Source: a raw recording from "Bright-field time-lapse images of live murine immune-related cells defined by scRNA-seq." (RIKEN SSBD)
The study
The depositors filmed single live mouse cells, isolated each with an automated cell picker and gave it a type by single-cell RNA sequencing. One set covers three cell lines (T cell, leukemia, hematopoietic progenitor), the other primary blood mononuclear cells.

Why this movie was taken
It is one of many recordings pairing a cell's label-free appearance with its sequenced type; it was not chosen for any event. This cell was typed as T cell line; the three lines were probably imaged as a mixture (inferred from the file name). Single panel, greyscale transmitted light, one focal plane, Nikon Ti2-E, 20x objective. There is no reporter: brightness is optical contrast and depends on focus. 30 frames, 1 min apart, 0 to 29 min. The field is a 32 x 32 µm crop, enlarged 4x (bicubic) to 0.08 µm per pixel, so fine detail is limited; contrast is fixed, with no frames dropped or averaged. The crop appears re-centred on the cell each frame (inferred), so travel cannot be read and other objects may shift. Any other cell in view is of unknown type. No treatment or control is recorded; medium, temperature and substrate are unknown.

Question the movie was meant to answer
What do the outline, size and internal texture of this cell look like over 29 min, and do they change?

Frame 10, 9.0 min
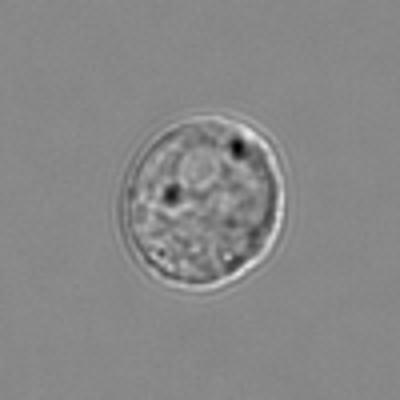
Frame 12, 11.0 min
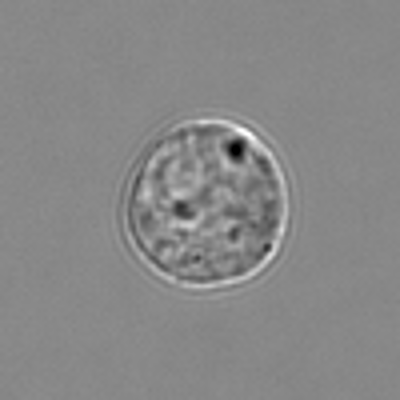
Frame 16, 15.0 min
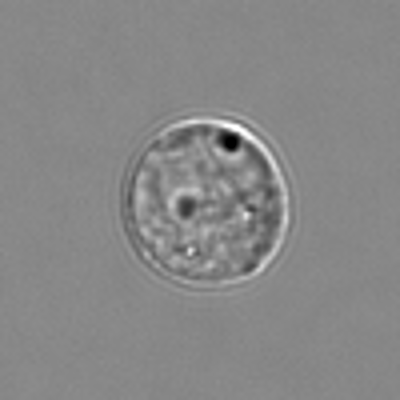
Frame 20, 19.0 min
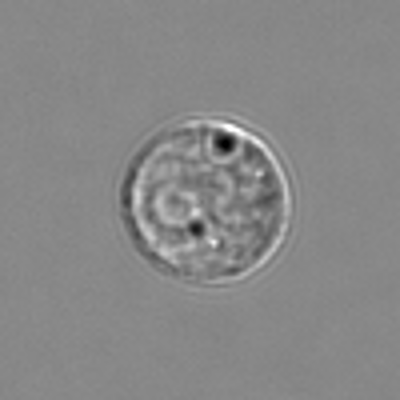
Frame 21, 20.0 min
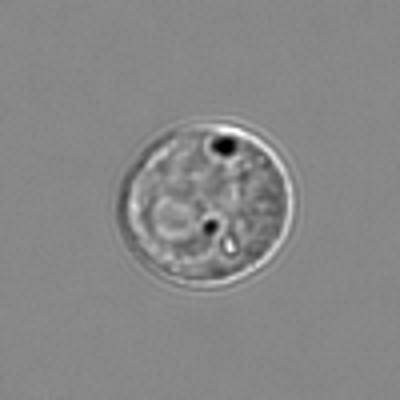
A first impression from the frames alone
An inner pair turns about 100-120 degrees as one unit while the marginal body turns only about 10-20 degrees. Seen: when both are clear (9, 12, 17, 18, 19 and 20 min), the pale disc and the left compact body stay roughly 2.5-3 µm apart. The line joining them swings counterclockwise from lower-left to nearly rightward, about 120 degrees by eye, and the pair's position about the cell centre turns by a similar amount. The right body at the margin advances only about 10-20 degrees. Inference: the near-constant separation suggests a largely in-plane turn of a coherent core, and the lagging marginal body suggests slip between core and cortex. The notes weakened the rigid-mass idea because of one step (19-20 min), but the longer interval supports it better. Nuclear or perinuclear rotation inside a slower cortex is the leading reading. A roll whose axis passes near the right body remains possible, but should foreshorten the pair more than is seen. From other work, nuclei with attached organelles can rotate inside some cells, but the nucleus is not identified here.

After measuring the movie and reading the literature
Cell interior turns while one edge body lags
In one round mouse T-line cell, a pale disc and a dark body each moved about 105 to 110 degrees around the cell centre in 11 minutes while a dark body at the edge moved about 15 to 20 degrees, but a single focal plane cannot tell interior slip from the whole cell tipping over.

Two limits come first. This is one cell, with none of five other movies offering the same landmarks. The tests that would separate core slip from a tumbling cell (3D imaging, a surface mark, a DNA label) cannot be run on one unlabelled focal plane.

What is seen is a real rearrangement inside a round cell. A pale disc with a bright rim, 2-3 um across, moves counterclockwise about the cell centre from 97 to 203 degrees between 9 and 20 min. The inner dark body advances 112 degrees, and the line joining them 123 degrees end to end (97 by fit). A dark body at the upper-right margin advances only 15 (22 by fit), and its distance from the disc doubles from 3.4 to 7.2 um. The first reader's end-point angles are right, and a flat spin of the whole cell is ruled out.

'As one unit' is too strong. From 9 to 13 min the disc moves 30 degrees, the inner body 8 and their line -2; most of the turn follows later. A common in-plane turn fits the pair to 0.43 um, against 0.18 um for the disc alone. Choosing clear frames made the pair look more rigid.

Slip is untested. Unmasked rings look slower at the margin, also with shading subtracted, but the slow marginal body lies in the outer ring. With the three bodies masked, texture turns counterclockwise at 30-48 px and at 54-66 px, the latter at 4-10 deg/min. The correlations are low, the p values are uncorrected over 24 tests, two rings show nothing significant, and the outer signal agrees with itself only in the sector beside the disc. Radial slowing is neither shown nor excluded.

Projection could produce the lag. Disc and marginal body fit one rigid 3D roll to 1.8 px, but synthetic slip, reversed and mirrored tracks fit too, so this only leaves the roll open. Against the roll, the three bodies together fit to 4.4 px, the disc stays crisp although placed about 3.5 um from mid-plane, and the marginal body stays dark throughout. For it, the marginal body vanishes after 22 min and bright puncta move counterclockwise in its area (leaving focus is inference). The disc is not shown to be the nucleus.

In plate12_58 two marginal bodies shift the same way by eye. The record mentions no rotation, and no source paper was found. The nearest paper opened reports nuclear and cytoplasmic rotation in isolated Caco-2 cells at about 50 deg/hr, with dorsal beads turning too. What remains new is a faster, brief turn in one T-line cell, of unknown cause.

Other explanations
1. Interior turning past a held marginal body (core-cortex or perinuclear slip), about 0.3. For: 15 deg against 106-112 deg; disc alone fits an in-plane turn to 2.2 px; flat whole-cell spin is ruled out by the growing disc-to-marginal distance. Against: the pair is not rigid; outer texture may also turn (weak); one marginal body does not mark the whole cortex; the disc's bright rim lies at 14-18 px radius, so 2-3 um across, and it is not shown to be the nucleus.
2. Separate organelle movements, about 0.25. For: from 9 to 13 min disc and inner body move differently, and the inner body wanders and reverses. Against: similar net advance over 11 min.
3. Artefact, about 0.05. Crop re-centring, fixed contrast or repeated frames cannot create relative motion between bodies. Projection can produce the apparent lag: that is the roll above. Choosing clear frames did make the pair look more rigid than it is.

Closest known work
PMC12387757 (passages opened), nearest: singly isolated Caco-2 cells show clockwise nuclear rotation with cytoplasm circulating the same way, about 50 deg/hr, actin-dependent; dorsal beads rotate too. Same: interior turns in a single cell. Differs: spread adherent epithelial cell, nucleus identified, hours long, about ten times slower. It mentions counterclockwise nuclear rotation in HFF and chiral nuclear rotation in zebrafish melanophores (those papers not opened). Left as new: only a faster, shorter turn in one round T-line cell with one lagging marginal body, cause unknown.
PMC12849310 (passages opened): detached Dictyostelium, cortical actomyosin flow while surface beads stay still. Same: inner layer moves past a still marker. Differs: linear cortical flow, other organism.
PMC6237597 (passages opened): mentions nuclear rotation in Caco-2 monolayers; little overlap.
Search entries only: PMC12582641 (keratocyte cell-body rotation); PMC12521481 and PMC5323858 (suspended cells rolled or rotated for imaging).

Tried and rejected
- Unmasked ring correlation: 102-113 deg at 30-48 px against 15-25 deg at 48-64 px, apparently slip. Not used as proof, because tracked bodies and fixed edge shading sit in these rings; masked results are weak. Re-run with shading subtracted but unmasked, the outer ring still peaks at only 0 deg (lag 1) and 4 deg (lag 2), which favours slip or residual bias by the marginal body.
- First unconstrained 3D fit: depth flipped between frames; step limits added.
- Rigid 3D fit as a discriminator: no power.
- Tracks of bright puncta: identities uncertain.
- Flat whole-cell spin: rejected.
- T-cell organelle rotation was searched only; a later search was refused.

